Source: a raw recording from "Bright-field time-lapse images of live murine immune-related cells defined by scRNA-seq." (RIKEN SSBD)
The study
The depositors filmed single live mouse cells without labels, then isolated each with an automated cell picker and profiled it by single-cell RNA sequencing, which assigned its type. One set covers three cell lines (T cell, leukemia, hematopoietic progenitor), the other primary blood CD4+ T, CD8+ T and B cells.

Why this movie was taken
It is one of many recordings linking a cell's appearance over time to its sequencing-defined type, and was not chosen for a particular event. This cell was typed as the leukemia line; the three lines were apparently imaged as a mixture (inferred from the file name). Greyscale bright field, Nikon Ti2-E, 20x objective, one focal plane; brightness is optical contrast and depends on focus, not a reporter. 30 frames, 1 min apart, 0 to 29 min. The field is 32 x 32 µm, enlarged 4x from 100 x 100 pixels (0.08 µm per pixel as shown), with fixed contrast and no averaging. The crop appears re-centred on the cell in each frame (inferred), so travel cannot be measured. No treatment, stimulus or control is recorded; medium, temperature and substrate are unknown.

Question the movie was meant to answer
What do the outline, surface and internal texture of this cell look like over 29 min, and do they change?

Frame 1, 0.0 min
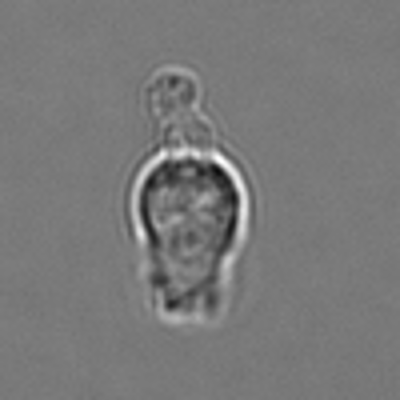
This is a single mouse leukemia-line cell, a white blood cell type that grows in suspension or with weak adhesion. Beneath its membrane lies an actomyosin cortex. In leukocytes generally, cortical tension rounds the cell, while local actin polymerization pushes out thin lamellae, and pressure can inflate blebs where membrane and cortex separate. When such cells polarize, protrusion concentrates at a front and myosin contraction at a rear, often drawn out as a uropod (PMC2808253). With no stimulus recorded, the movie asks how far this architecture remodels by itself over 29 min in a cell whose identity comes from sequencing.

The cell is already polarized, about 20 µm long, with a rounded body roughly 9 µm wide that probably holds the nucleus. From one pole it extends a narrow, two-lobed, knobbed process about 4 µm wide; this could be a uropod-like tail, a bleb chain or a thin protrusion. Its low contrast need not mean little thickness, because transparent structures nearly vanish in bright field when exactly in focus (PMC3928359), so the process may simply lie at another height than the body. At the opposite pole the body tapers into a blunt, uneven, folded end, plausibly a ruffling lamella. Which end leads cannot be told from one frame. The smooth, continuous body margin suggests an intact cell, and its mottled interior probably reflects nucleus and organelles, which cannot be separated without labels.

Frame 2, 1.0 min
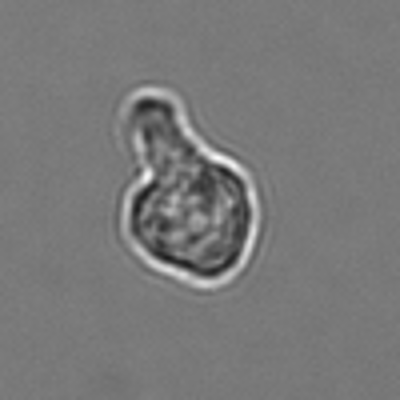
The cell has reorganized its folded pole within a minute: the fold has been withdrawn into a smooth, rounded margin, while the knobbed process remains at the other pole as one blunt protrusion, assuming the poles kept their orientation. The cell shortens from about 20 to 16-17 µm, mostly by losing the folded end, as its body broadens by less than 1 µm, so material was probably redistributed rather than lost.

The process is still about 4 µm wide and reaches about as far from the body's centre. Its outline is now as strong as the body's, and the bright edge that separated the two has opened into a broad neck through which mottled texture runs. Cytoplasm may therefore have filled a formerly thin process, pushed by cortical contraction elsewhere, as when other leukocytes drive flow into a pressure-filled pseudopod. Alternatively, an already full, uropod-like process has moved out of the focal plane and so gained contrast; the unchanged width and reach make this at least as likely. Focus does not readily explain the lost folds. Without travel the front remains unknown.

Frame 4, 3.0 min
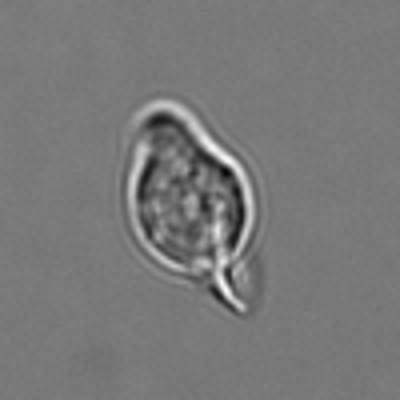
The cell draws its stout protrusion back into the body, then puts out a thin structure at the opposite pole. The protrusion first shortens to a round knob while the body rounds to nearly 11 µm across at 2 min, as expected if cortical tension pulls it toward a sphere. By 3 min the knob has merged into a broad shoulder and the body is egg-shaped again.

Within that last minute, a faint flap with a sharp, curved ridge emerges about 3-4 µm beyond the smooth pole. The ridge continues over or under the body, so this is probably a thin lamella folded or seen edge-on, built by actin polymerization; a retraction fibre or an attached fragment is less likely but possible.

A thin, folded structure has thus returned to the pole that bore folds at the start, if the cell has not turned. This favours a lasting axis with a ruffling front and a uropod-like opposite end, and weakens the pseudopod reading, though direction of travel remains unknown.

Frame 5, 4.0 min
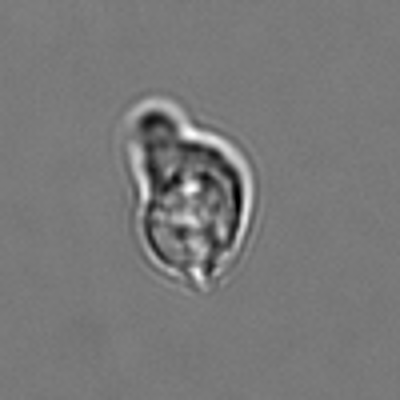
The cell withdraws its thin flap and reshapes the opposite shoulder into a knob, so both poles again change within a minute while the axis between them persists. At the flap pole only a short, bright ridge of about 1-2 µm remains, and the fold that ran across the body is gone. Such quick loss fits an actin-built lamella folding back or disassembling, and makes an attached fragment less likely, although tilting out of focus could hide part of it.

The knob, 3-4 µm wide, appears mainly because its base narrows: both flanks now curve inward while its tip extends little relative to the body. This suggests local cortical contraction, probably by myosin, rather than a bleb inflating outward. Its smooth, dark interior may hold few organelles, or lie at another height.

Inside the body, a curved boundary now encloses coarser, brighter texture, possibly the nuclear edge, though a focus shift or rotation could also reveal it.

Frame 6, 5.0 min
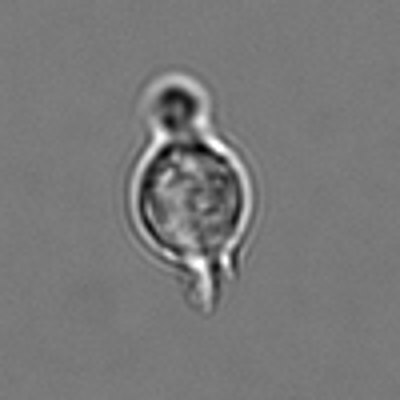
The cell completes the constriction at the base of its knob and rounds up the rest of its body, while its opposite pole again pushes out thin projections. The knob, 3-4 µm wide, now sits on a distinct neck roughly in line with the body. Both flanks pinch inward as the body becomes nearly circular, about 9 µm across, which fits cortical tension with myosin contraction at the neck. Because the knob also stands farther out, some cytoplasm was probably squeezed into it, so a bleb-like contribution is more plausible than at 4 min.

At the other pole, the cell extends a narrow, ridged flap about 3-4 µm, with a shorter spur beside it. These may be separate protrusions or the edges of one folded lamella. Their third appearance at this pole supports repeated actin-driven ruffling along a lasting axis.

The coarse texture and curved internal boundary have given way to finer mottling, weakening the nuclear-edge reading, though rotation or focus could explain this.

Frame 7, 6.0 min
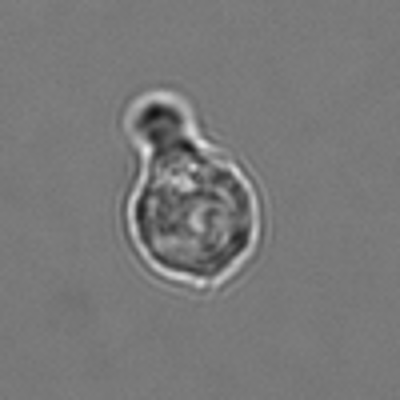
The cell retracts its thin projections and stops narrowing its neck, so the constriction of the last two minutes does not progress toward pinching off. The neck changes little, from roughly 3.4 to 3.8 µm, close to the finest detail resolved here. The dark margin that had closed off the body beneath it is fainter and interrupted, with mottled cytoplasm reaching the knob's base. Myosin tension there may have eased slightly, letting cytoplasm pass between the two, but a small tilt of the cell would look similar. The knob stays 4-5 µm wide but leans to one side, leaving one flank sloping and the other sharply shouldered.

At the opposite pole, only a blunt corner with a small bright point marks the lost flap and spur. This is the third withdrawal there, supporting repeated short-lived lamellae. The body widens by less than 0.5 µm, too little to show where their membrane and cytoplasm went.

Nested arcs now curve through the body, with bright granular texture between them and the neck. They partly revive the nuclear-edge reading, but a lamella folded against the body or a change of focus could also produce them.

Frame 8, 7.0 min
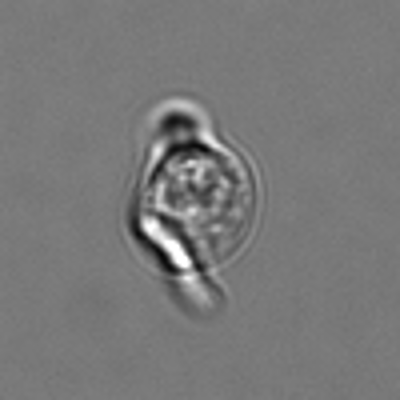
The cell raises a large folded structure at its ruffling pole, the fourth protrusion there and the most extensive so far. A ridge about 5 µm long crosses one flank of the body and continues into a faint, blunt lobe 3-4 µm beyond it. The ridge's intense contrast and the body edge faintly visible past it suggest that it stands above or below the body, probably as a lamella curled into a thick fold by actin growth and cortical pulling. A passing fragment is possible, but this site's history makes a cell-derived fold likelier.

At the opposite pole, the knob becomes shorter and broad-shouldered, and a dark arc again separates it from the body. The opening at 6 min was therefore brief, or partly an effect of tilt or focus, so easing of myosin tension there is less certain.

The nested arcs have given way to coarse granules, again weakening the nuclear-edge reading. The body's far margin is fainter, from local thinning or a height change.

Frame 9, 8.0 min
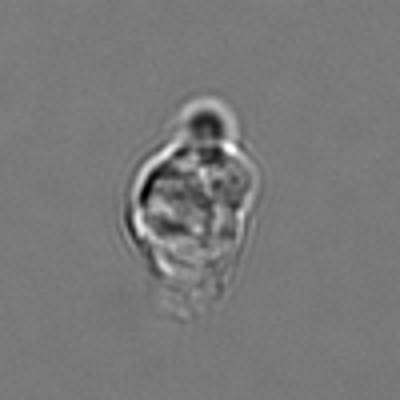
The cell replaces its thick fold with a broad, thin, rippled sheet at the same pole, so the lamella has probably unfolded or been rebuilt lower and flatter. The intense ridge is gone, and faint wrinkled texture about 6 µm wide now tapers 4-5 µm beyond the body to a ragged edge. Such low contrast suggests little thickness, as in an actin-filled lamella with few organelles, although nearness to the focal plane would also weaken it. The sheet's continuity with the body weakens the passing-fragment reading. A roll of the cell could also turn an edge-on sheet face-on, and would help explain how suddenly the ridge vanished.

At the opposite pole, the knob stands out from sloping shoulders but keeps its width of about 4 µm, and its base is no narrower than a minute ago. The neck is therefore held rather than newly constricted, consistent with a lasting, uropod-like end. The knob's axis has meanwhile swung by about 25°, so the cell has turned. One flank of the body also dents inward, plausibly local cortical contraction or the junction between body and lamella. Coarse bands replace the granules inside, again without a convincing nuclear outline.

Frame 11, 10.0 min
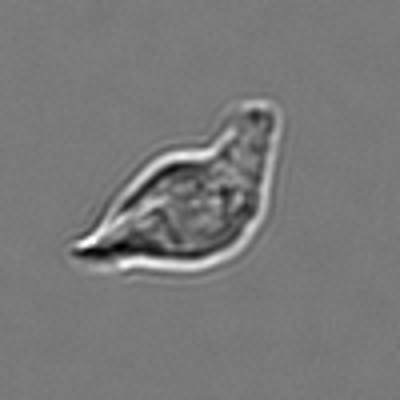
The cell withdraws its rippled sheet, then stretches into a bent spindle as its knob opens into a stout process. By 9 min the sheet has gone, apart from a faint thin margin on one side, and the cell is a compact pear about 16 µm long, with a dark arc still setting off the knob. By 10 min that arc and the neck are lost. Mottled texture runs from the body into a blunt process that tapers steadily, recalling 1 min and suggesting that the constriction relaxed while cytoplasm flowed in.

In the same minute, the former ruffling side draws out into a sharp, high-contrast point, bringing the cell to about 19-20 µm while its body keeps its width. The extra length is therefore mostly tip rather than cytoplasm squeezed from the flanks. The point could be an adherent tip under tension or a lamella gathered edge-on; a fold running from it along the body favours the lamella. The whole axis swings by nearly 30° as this happens, with the process still on the knob's side, so the cell turns while keeping its two ends. A tapered end opposite a filling process leaves open whether polarity has reversed or either pole can extend, and travel remains unmeasurable.

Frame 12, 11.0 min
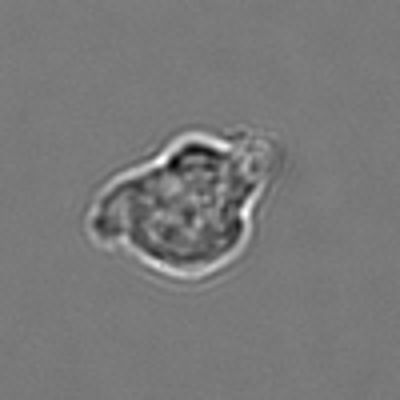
The cell pulls in both elongated ends and rounds its body slightly. It shortens from about 20 to 17 µm as the body broadens by only about 0.5 µm, consistent with cortical tension gathering the ends back, mostly from the thin tip. The sharp tip becomes a blunt lobe with mottled contents, so it either let go of the substrate or was only a gathered lamella.

At the opposite pole, the stout process gives way to a ragged, low-contrast patch about 3-4 µm across, where the smooth margin is interrupted. This could be thin, actin-driven ruffling at what had been the knob pole. However, it sits where the process was and recalls the faint knobbed process at 0 min. It is therefore at least as likely that the same process is crossing the focal plane, where transparent structures nearly vanish (PMC3928359). An exchange of character between the poles is not established.

Beside the patch, one flank bulges between shallow indentations, plausibly where the cortex is weaker or where a small bleb is forming.

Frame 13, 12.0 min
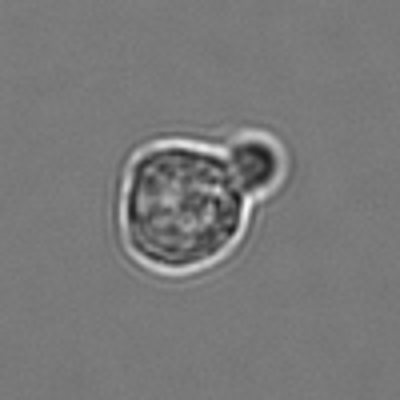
The cell gathers itself into a nearly round body and again shows a smooth, spherical knob exactly where the ragged patch lay a minute earlier. The blunt lobe at the opposite pole is fully withdrawn and the bulging flank has flattened, so the body is now about 10 µm across, consistent with cortical tension evening out and the small bulge not developing into a bleb.

The knob is about 4 µm wide, with a dark, fairly uniform interior and no bright margin sealing it from the body. Its position, size and distance from the body match the patch, so the simplest reading is one lasting knob, probably uropod-like, that passed through the focal plane at 11 min and now lies clear of it. Pressure from the rounding body may also have driven cytoplasm with few large organelles through the open neck, inflating a bleb where the cortex was thin, but this is not needed to explain the change.

Either way the poles have not exchanged character: the knob stays at its old end. Granules and arcs inside the body again give no definite nuclear outline.

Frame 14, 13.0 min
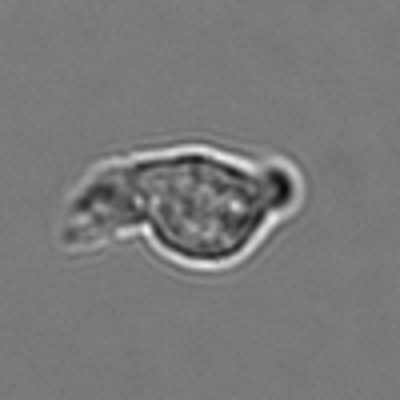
The cell breaks its rounded symmetry again, pushing a broad lobe out of the pole opposite the knob and lengthening from about 15-16 to 19-20 µm. The lobe reaches 6-7 µm beyond the body within a minute. Mottled texture shows that cytoplasm, and probably organelles, has entered it, while its faint, uneven tip suggests a thin margin built by actin polymerization. The body narrows by less than 1 µm, so cortical contraction supplies at most part of the volume. Such speed could also reflect a folded lamella opening out, or a turn of the cell exposing one already there.

One flank runs smoothly into the lobe, but the other meets it at a sharp notch, plausibly a local contractile band or the edge of a fold.

The knob shortens and the body now tapers into it. Since 7 min the knob's axis has swung in steps through about 90°, always in the same sense, with a knob or blunt process at that end throughout. A pole that survives such a turn is more like a uropod than a simple bleb, because blebs in other cells usually retract within 1-2 min (PMC4632591). This supports the early front-and-uropod axis, with direction of travel still unknown.

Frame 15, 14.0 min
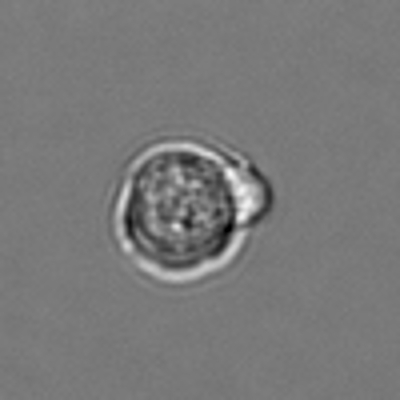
The cell collapses its broad lobe and rounds up to its most compact shape so far, shortening from about 19-20 to 13 µm in a minute. The body becomes nearly circular, about 10 µm across, as expected if cortical tension draws the lobe's cytoplasm back in. That the lobe formed and disappeared in two minutes suggests it was never firmly anchored.

In the same direction as the former knob, a cap about 5 µm wide at its base stands roughly 3 µm beyond the body. Its contrast is reversed, with a bright interior and dark rim, so it now lies on the other side of the focal plane from where the knob was. The likeliest reading is the knob itself swung up or down, though a new bleb or folded lamella is possible. The cell has therefore probably partly tipped, which would exaggerate the shortening and could hide some of the lobe above or beneath the body. This weakens any conclusion about which pole leads.

Finely granular texture fills the body, and arcs run just inside the margin away from the cap, possibly the nuclear edge or folded surface membrane.

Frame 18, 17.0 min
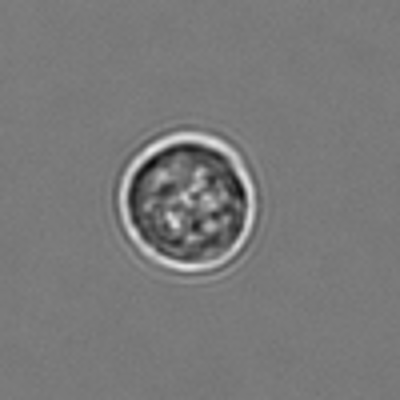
The cell absorbs its last protrusion and becomes almost spherical, the first time in the movie that neither pole carries a projection. At 15 min the cap is a smooth dome about 5-6 µm wide, with a single bright granule inside and the body's edge crossing its base. By 16 min that edge has opened and the cap has merged into an oval body, a similar granule lying near the thin rim. By 17 min only a slight flattening remains on that side, and the outline is smooth and about 10-11 µm across.

The dome stays in the old knob's direction, so it is probably the knob being drawn in, or swinging beneath the body. Reabsorption within two minutes is also the pace of a bleb, which in other cells retracts over 1-2 min as a rebuilt cortex contracts under its membrane (PMC4632591). The smooth dome weakens the folded-lamella reading from 14 min.

Cortical tension is now probably nearly even, so polarity is lost or paused, unless the cell is seen end-on. The intact margin gives no sign of death. Coarse granules fill the interior, without a clear nuclear outline.

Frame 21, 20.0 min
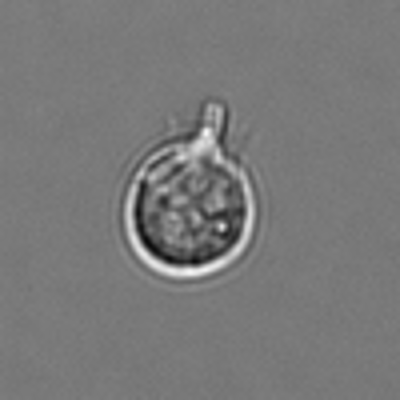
The cell stays nearly spherical for about two more minutes, then abruptly breaks symmetry again, so the 17 min state was a pause in protrusion rather than a lasting loss of it. Through 19 min its margin remains smooth and about 10-11 µm across, as expected if cortical tension is nearly even. An end-on view could still hide protrusions above or below the body.

By 20 min the cell bears a narrow, blunt process about 3-4 µm long and 1-2 µm wide, on a bright, triangular base. Its slender shape and the parallel ridges running from the base along one shoulder suggest an actin-built lamella folded or seen edge-on, rather than a rounded, pressure-inflated bleb. Faint strands nearby may be filopodia or the sheet's out-of-focus edges. The margin on this side has lost its usual bright edge, so this end probably stands at another height than the rest of the body.

The process emerges roughly 60° round the margin from where the dome was absorbed. That could be a new site, but a turn during the round phase prevents matching it to an earlier pole. The body barely shrinks, so little cytoplasm has probably moved into it.

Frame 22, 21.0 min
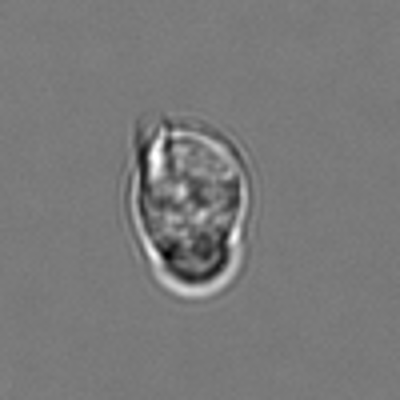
The cell rebuilds a two-ended axis within a minute of breaking symmetry, with a folded, thin structure at one end and a broad, constricted knob at the other. Its body narrows from about 10 to 9 µm as total body length grows to nearly 14 µm, so cortical contraction along the flanks probably pushed cytoplasm into the new end. The knob, 5-7 µm wide, extends about 4 µm beyond a sharp notch on one flank and a shallower bend on the other. Mottled contents and this partial waist suggest a contractile, uropod-like end, though a broad bleb is also possible.

The slender process no longer stands free. An intense ridge about 4-5 µm long now overlaps the body along one flank, with only a faint tip beyond it, as if the lamella had folded back or been swept sideways over the surface. Rotation could contribute. The pairing resembles the ruffle-and-knob arrangement of 5-8 min, suggesting that polarity readily re-forms after rounding, but not which end leads.

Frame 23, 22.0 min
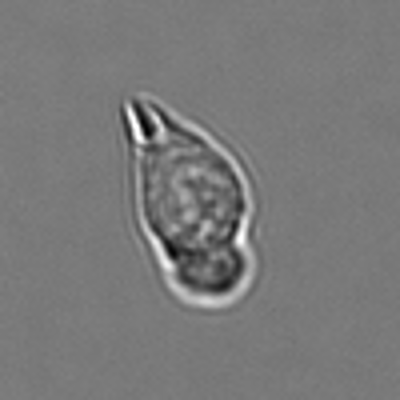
The cell stretches along its re-formed axis, drawing one end into a tapered, folded tip while the notch beside its knob deepens. It lengthens from about 14 to 18 µm while its body stays near 9 µm wide, so part of the gain is probably thin lamella or material from another height rather than cytoplasm squeezed from the flanks.

The ridge that overlapped the body now stands beyond it as two bright ridges flanking a dark wedge, 3-4 µm long, with both flanks converging on them. This suggests an actin-built lamella that has swung outward and gathered into a pleat, possibly held under tension by adhesion, so the folding back at 21 min was brief or partly rotation.

At the opposite end, a dark arc begins to separate body from knob, whose mottled contents show it holds cytoplasm. The waist is still about 6 µm wide, only slightly narrower than the knob, and it dents mainly one flank. Myosin contraction there is possible, but a one-sided bend or fold between body and knob fits as well, so a uropod-like end is favoured only weakly over a broad bleb. The sharp tip recalls 10 min, when the waist was open, so tip extension and neck shape need not be coupled.

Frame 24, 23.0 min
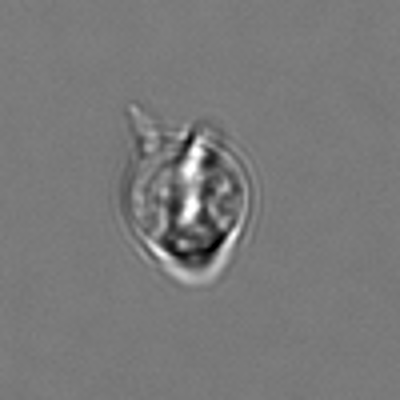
The cell gives up its stretched shape and absorbs most of its knob, so the notch beside it disappears instead of deepening into a constriction. It shortens from about 18 to 14 µm while the body broadens slightly to 9-10 µm, and the notched flank becomes a smooth taper into a blunt end. Cytoplasm has probably flowed back through the wide neck under cortical tension, unless this end has tilted out of view. The notch was therefore short-lived, which further weakens a stable uropod at this end.

At the opposite end, the cell loosens its pleated tip into a faint triangular sheet reaching 2-3 µm beyond the body, with a fine point. From the sheet's other edge, an intense, interrupted ridge about 7 µm long runs across the body. This continuity suggests an actin-built lamella folded over or under the cell, as at 3 and 21 min, perhaps after losing tension or adhesion. A crease in the body surface or rotation could look similar, and the ridge obscures any nuclear outline.

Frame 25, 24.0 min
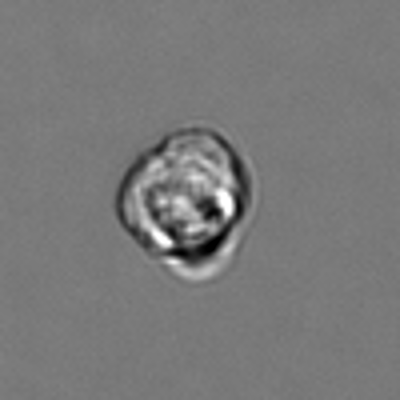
The cell pulls in its thin triangular sheet and compacts, shortening from about 14 to 12 µm as its body widens to 10-11 µm. It also tips: most of its margin turns from bright to dark, as happens when a transparent edge crosses the focal plane (PMC3928359), while only the former knob end keeps its bright rim. The two ends therefore lie at different heights, and part of the apparent rounding is probably the axis seen foreshortened, with cortical tension gathering the rest.

The long ridge across the body disappears together with the sheet. This fits a single folded lamella better than a permanent surface crease, although the change of height could hide either.

At that pole the cell now shows a smooth, broad dome, about 5 µm wide, set off by a shallow shoulder on one flank. Its finely mottled interior suggests cytoplasm filling a low bleb or a reabsorbed lamella base. The opposite end is reduced to a short cap beyond a dark band, so the former knob is nearly absorbed or foreshortened, and a slight waist may persist.

Inside, bright streaks on both flanks partly enclose a coarse, rounded area about 6-7 µm across, possibly the nucleus or folded membrane; with the rim's contrast reversed, an edge effect is likelier.

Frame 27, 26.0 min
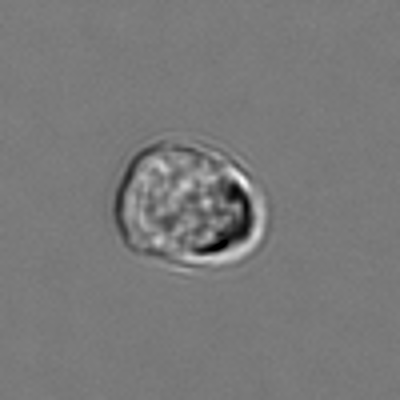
The cell finishes absorbing both end structures and becomes a compact, nearly smooth egg, while the whole cell appears to turn. By 25 min the dome and its shoulder have merged into a continuous margin, with only tiny points on its top, and the opposite cap has shrunk to a thin rim. Cortical tension has probably drawn this surface in, further weakening the idea of a stable uropod, although the largely dark margin means the cell is still tipped and its ends may be hidden.

By 26 min the cell is about 12 by 10 µm, clearly less round than at 17-19 min, and its long axis has swung by about 60°. The bright rim that marked the former knob end swings in the same sense by about 40°, so a turn of the whole cell is likelier than a new bulge along one flank. That rim is now a crescent about 1 µm wide at the end of the new axis, probably the steep edge of the end that lies at another height.

Fine mottling replaces the rounded inner area seen at 24 min, so its nuclear reading now looks unlikely; the streaks probably came from membrane or edge optics.

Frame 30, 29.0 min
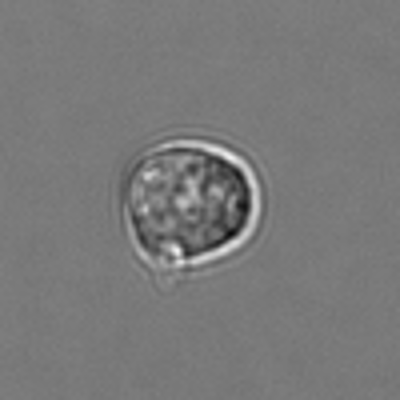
The cell smooths its margin without becoming a sphere again, then puts out a small protrusion. At 27 min a band about 1-1.5 µm wide lies along one flank, set off by a sharp inner contour. This could be a low, broad bleb with the old cortex still beneath it, or a tilted double edge. By 28 min the contour has gone and the cell is a smooth oval of about 12 by 10 µm, consistent with reabsorption or with the cell levelling out. Its persistent elongation, against the nearly circular outline at 18-19 min, suggests that cortical tension is not fully even or that some polarity remains. The narrow bright rim now runs almost all round, so the 26 min crescent was probably edge optics rather than a thin cytoplasmic margin.

At 29 min the cell puts out a faint projection about 2 µm long, with a bright spot at its base, near where the band lay. Its low contrast and slenderness favour a small actin-built fold, though a tiny bleb or attached debris is possible. The body barely shrinks. Renewed protrusion after this incomplete rounding suggests that the cortex remains active, while coarse granules still reveal no nuclear outline.

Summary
This leukemia-line cell repeatedly breaks its round symmetry and recovers it, probably as cortical tension competes with local protrusion. Through 0-13 min it is mostly elongated, with thin, folded projections (3, 5, 7 and 8 min) generally opposite a knob or stout process. The folds fit actin-built lamellae. The knob, about 4 µm wide, holds its end for some 13 min while the axis swings through about 90° (7-13 min), longer than a typical bleb lasts (retraction in 1-2 min elsewhere, PMC4632591), so it is more uropod-like. Length swings between about 12 and 20 µm, often within a minute, while body width changes by only about 1 µm; thin sheets, tips and tilting therefore account for much of the length. After a broad lobe collapses (13-14 min), a dome at the knob's site is absorbed and the cell stays nearly spherical, about 10-11 µm across, at 17-19 min. It rebuilds a fold-and-knob axis at 20-22 min, tips and turns as it compacts (24-27 min) into an oval of about 12 by 10 µm (28 min), and puts out a small projection at 29 min. The margin stays intact, with no sign of death or division. Actin, myosin and the leading end remain inferred or unknown.

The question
The movie answers clearly for outline and surface, and only partly for internal texture. The outline changes strongly and reversibly: elongated with two differentiated ends (0, 10, 22 min), pear-shaped with a knob (5, 6, 12 min), nearly spherical (17-19 min) and smoothly oval (28 min). The surface alternates between a smooth margin and thin sheets or ridges (3, 7, 8, 21, 23 min). The interior stays mottled to granular, but its bands, arcs and granules rearrange between frames (6, 12, 21, 29 min). One focal plane cannot separate organelle movement from rotation or focus: the knob's contrast fades or reverses (0, 11, 14 min) and so does most of the rim (24-25 min), and no nuclear outline persists. Three other recordings of the same line also show elongated, changing cells, and one keeps a knob opposite ragged folds in almost every frame, so this pattern is not unique to this cell. A few cells cannot show how typical it is.

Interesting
1. The cell rounds fully once (17-19 min) and partly again (28 min), and each time protrudes again. This could mean an excitable cortex cycling between even tension and protrusion. The first rounding is clear apart from possible end-on views; a cycle is a guess from one full and one partial episode. Hours-long 3D imaging of F-actin and myosin reporters, with and without ROCK inhibition, would test it.

2. Folds and knob tend to occupy opposite ends, and the knob seems to keep its end through a 90° turn. Its ragged look at 11 min probably comes from crossing the focal plane rather than from a switch to ruffling. Confidence in one lasting pole is moderate up to 14 min; after the round phase the poles cannot be matched. A uropod marker, focal stacks and uncropped tracking would show whether poles persist and which leads.

3. The knob sits on a neck (5 min) that opens into a smooth process (10 min) without pinching off, perhaps a reversible contractile ring controlling cytoplasmic flow. The change from 5 to 6 min is only about 0.4 µm, and the 22 min waist is wide and mostly one-sided, so confidence is low to moderate for the shape and low for the mechanism. Myosin imaging with a cytoplasmic tracer, plus blebbistatin, would test it.

